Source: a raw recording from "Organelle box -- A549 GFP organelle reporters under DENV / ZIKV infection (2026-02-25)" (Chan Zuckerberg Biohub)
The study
Live human lung adenocarcinoma A549 cells, each well carrying one of five GFP organelle markers, were imaged in 3D every 6 h on a spinning-disk confocal: two uninfected wells, one dengue-infected, one Zika-infected.

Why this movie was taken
It is one of nine fields from Zika well D5, in a collection built to compare organelles and cell form across conditions; it was not chosen for any event. Left: GFP-tagged GOLGA2, a Golgi marker, as a maximum projection that may not span the full cell depth (gamma 0.7, fixed contrast, brightest parts may saturate). Only a minority of cells on the plate appear to carry the tag. Right: label-free phase, one plane, reconstructed from brightfield. No channel reports which cells are infected. There are four frames, at 0, 6, 12 and 18 h after the first; filming began a few hours after virus addition, exact delay and dose not given. Scale 0.352 µm per pixel. Cells can move, divide or detach unseen between frames; bleaching, drift and focus are uncorrected. Fields of one well may overlap and are not independent replicates.

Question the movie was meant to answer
In a Zika-exposed well, do the distribution and brightness of the Golgi marker, and the shape, number and condition of the cells, change or stay the same over 18 h?

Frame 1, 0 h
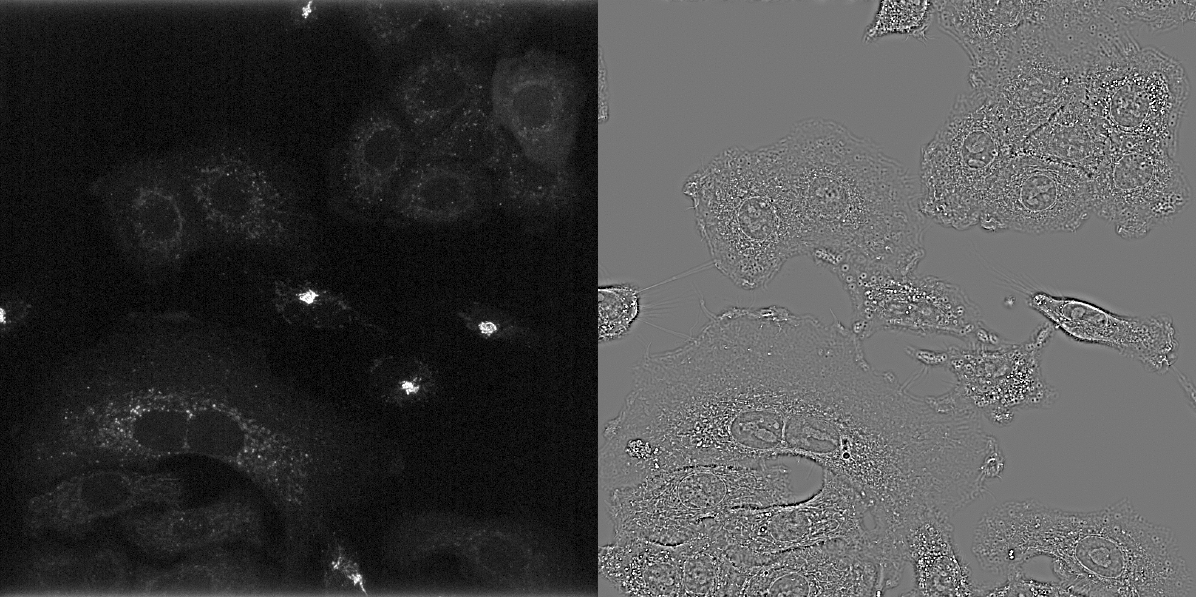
These A549 lung epithelial cells each depend on a Golgi that receives proteins from the ER, modifies their glycans and sorts them onward. GOLGA2 (GM130) sits on the cis face, where it helps tether incoming vesicles and link stacks into a ribbon, which microtubules and dynein normally hold beside the centrosome. Zika is known to replicate on remodelled ER membranes, and its immature particles pass through the Golgi for glycan processing and furin cleavage of prM, so the movie asks whether exposure disturbs this organelle or the cells.

At this first time point, the six clearly tagged cells have compact, intense GOLGA2 clusters, consistent with intact ribbons, though the one at the lower edge is more drawn out. Most other cells show only faint perinuclear puncta and haze, probably autofluorescent lysosome-like granules in cells without the tag, so I would not read these as dispersed Golgi. The same caution applies to the huge, thinly spread cell with two adjoining nuclei, possibly a product of failed cytokinesis.

The cells are attached, in spread islands or as narrower single cells with thin processes, and nuclei and nucleoli are clear in many. Nothing yet shows overt damage, but infection of any individual cell is unknown.

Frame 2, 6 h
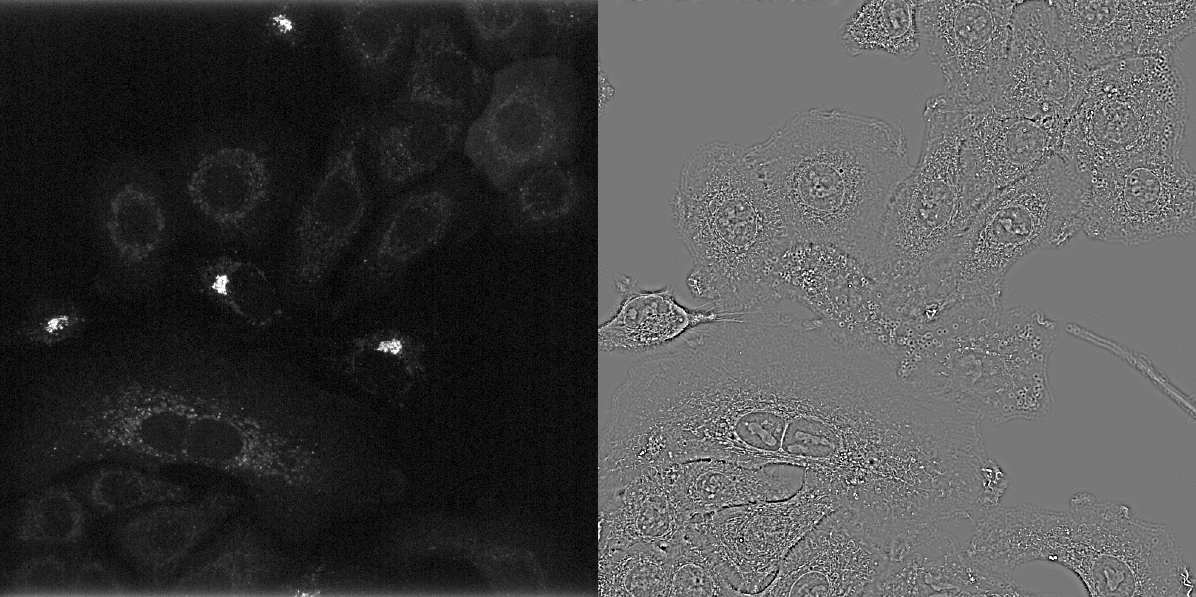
Over these six hours the cells mainly moved and spread, while the Golgi kept its organisation. The upper island and the neighbouring pair advanced into open substrate and now touch, and the small tagged cell with thin processes has flattened into a broad sheet, probably through actin-driven protrusion and new adhesions. Nuclei remain clear, with no obvious rounding or loss of attachment.

If the two central tagged cells are the same ones as before, each still holds one bright GOLGA2 cluster beside its nucleus, now on a different side. That suggests the centrosome and Golgi, or the nucleus, repositioned as the cells moved, rather than the ribbon scattering. Their slightly altered outlines are within ordinary remodelling, and saturation hides modest intensity changes. A tagged cell has entered more fully from one edge; another is gone, perhaps having crawled out, since a long process remains nearby. The two-nucleus cell has barely changed. No Zika effect is evident, though these cells may be uninfected or early in infection.

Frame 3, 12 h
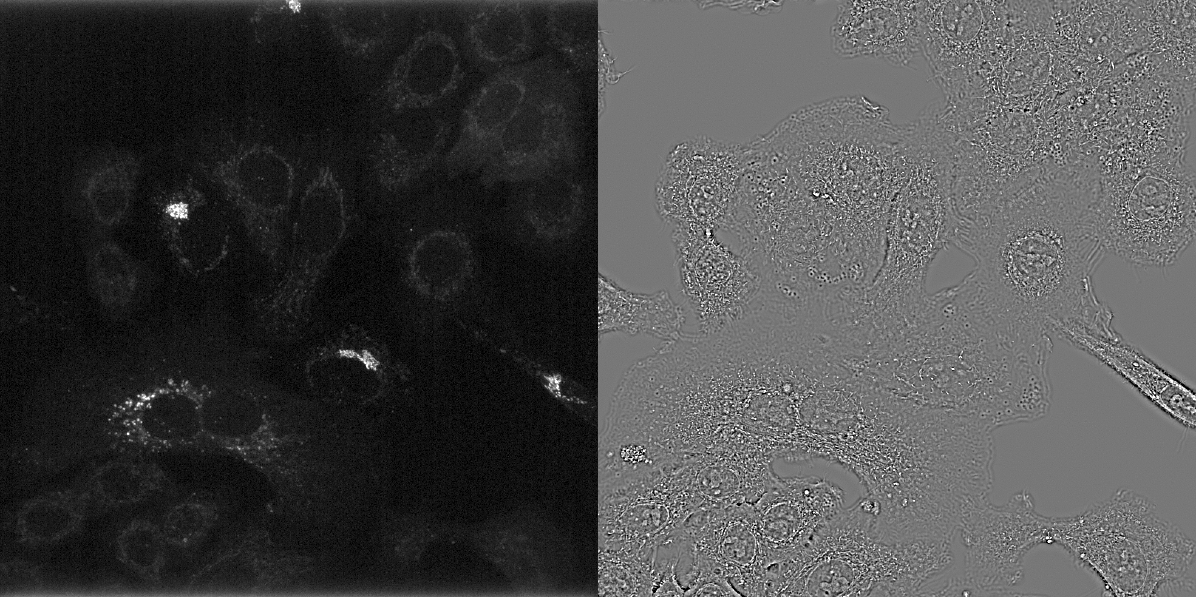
The well-labelled cells still maintain assembled Golgi ribbons while they migrate. If I am following the same two central cells, one has moved up between its island neighbours with its GOLGA2 cluster compact, while the other's ribbon has stretched along its nucleus, as ordinary remodelling can do. The spindle-shaped tagged cell at the right edge supports the earlier guess that its owner had crawled out, leaving its process in view. The left-edge cell has now largely carried its Golgi out of view.

The two-nucleus cell has changed most: puncta beside one nucleus are larger and roughly twice as bright as at 6 h, while those beside the other nucleus and in other dim cells are no brighter. This could mean accumulating lysosomes or, if the cell weakly carries the tag, dispersed Golgi elements. Its nuclear outlines have also blurred while nuclei just below stay crisp, so the cell may have thickened or shifted in focus. The gap along its lower margin was there from the start and has only changed shape as the neighbouring cells rearranged, so it is not evidence of retraction.

Two smaller cells at the island's left edge, still joined by a narrow neck, are probably daughters of an unseen division, and in the lower island two small nuclei lie where one larger one was. Cells remain attached, and nothing here is specific to Zika.

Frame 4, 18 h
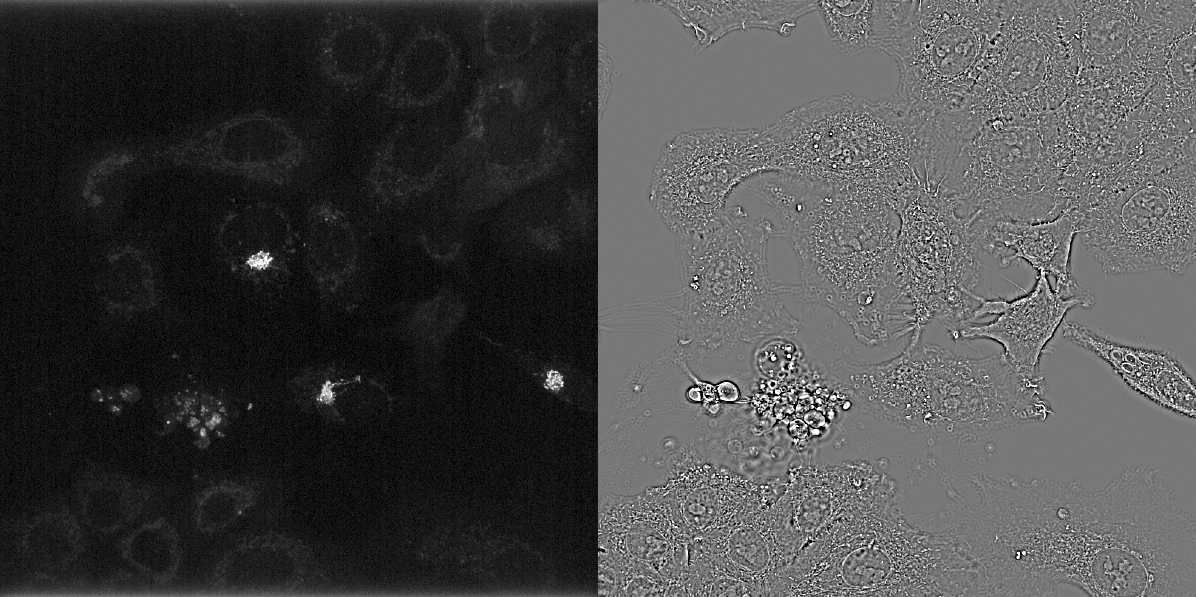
The large two-nucleus cell has almost certainly died. Its broad sheet has collapsed into a heap of refractile blebs and vesicles with a few separate fragments beside it, and neither nucleus is recognisable. This breakup resembles apoptosis, though without a caspase or membrane-integrity marker the route is unproven. Its brightened puncta at 12 h may have been early stress. Clumped signal in the remains could be tagged Golgi fragments or autofluorescence. In two other fields of this Zika well similar blebbed cells appear from 6 h onward, while three uninfected fields imaged the same way show none, only rounded cells and pairs that look mitotic. That makes a virus-related death more likely than imaging stress alone, but this is one infected well, and failed division or another cause in this particular cell remains possible.

Where one spread cell with a round nucleus sat beside the upper island, two small angular cells now stand joined by a narrow bridge, probably daughters of an unseen division; shrinkage of stressed cells is an alternative.

The two central tagged cells, if still the same ones, keep assembled ribbons: one compact on another side of its nucleus, the other gathered into a cluster with a thin extension. The spindle cell's Golgi is compact too. With one death among mostly attached, spread neighbours, this field shows no general Golgi dispersal or cell loss by 18 h.

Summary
These A549 cells keep the Golgi as a compact ribbon near the nucleus while they crawl, spread and make contact. GOLGA2 marks its cis face, which receives ER cargo and, in infected cells, lies on the known exit route of Zika particles. At 0 h the six clearly tagged cells held compact clusters, one more drawn out. By 6 h the upper island and neighbouring pair had advanced and met, and a thin-processed tagged cell had flattened. The two central tagged cells, if followed correctly, carried their Golgi on new sides of the nucleus at 6 h. At 12 h one ribbon had stretched along its nucleus, and by 18 h it had largely regathered, consistent with reversible remodelling. The large two-nucleus cell showed brighter puncta beside one nucleus at 12 h, then lay collapsed into blebs and fragments by 18 h, almost certainly dead. Small paired cells at 12 and 18 h, joined by narrow bridges, probably reflect unseen divisions.

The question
The movie answers this partly. In the followed tagged cells, GOLGA2 moved and changed outline but stayed assembled in all four frames, with no sustained dispersal. In other cell types infected with Zika, GM130 was seen dispersed at 48 h [PMC8648732], so 18 h may be too early, or these cells may be uninfected. Brightness is unresolved because clusters saturate and bleaching and focus are uncorrected. Clearly tagged cells fell from six to three, but at least some left or re-entered across the edges, so this is not evidence of loss. Most cells stayed attached and spread; the two-nucleus cell's death between 12 and 18 h is the clear exception. Similar blebbed deaths recur in two other fields of this well and are absent from three uninfected fields, which points toward a Zika-related effect on cell condition. Infection status is unknown, few cells are tagged and the Zika fields share one well, so this remains a suggestion, and neither a Golgi effect nor resistance to one can be concluded.

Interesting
First, puncta roughly doubled in brightness from 6 to 12 h beside one nucleus of the two-nucleus cell before it died, while other dim cells did not brighten. This could be lysosomal stress, or Golgi dispersal if the cell is tagged. The sequence is clear, but the cause is not, and it is one cell. Frequent imaging with lysosome, caspase and viral-protein markers, in infected and uninfected wells, would test it.

Second, the Golgi changed sides of the nucleus in migrating tagged cells. The centrosome may reorient as neighbours and free edges change, or the nucleus may rotate. I am moderately sure of the shift, less of cell identity across 6 h gaps. Centrosome and nuclear labels filmed every few minutes would separate these.

Third, two small angular cells joined by a narrow bridge at 18 h stand near where one spread cell with a round nucleus was at 12 h. Division is likely but unseen; shrinkage under stress or arrival of other cells remains possible. A histone reporter with frequent imaging would decide, and viral staining would show whether infected cells still divide.

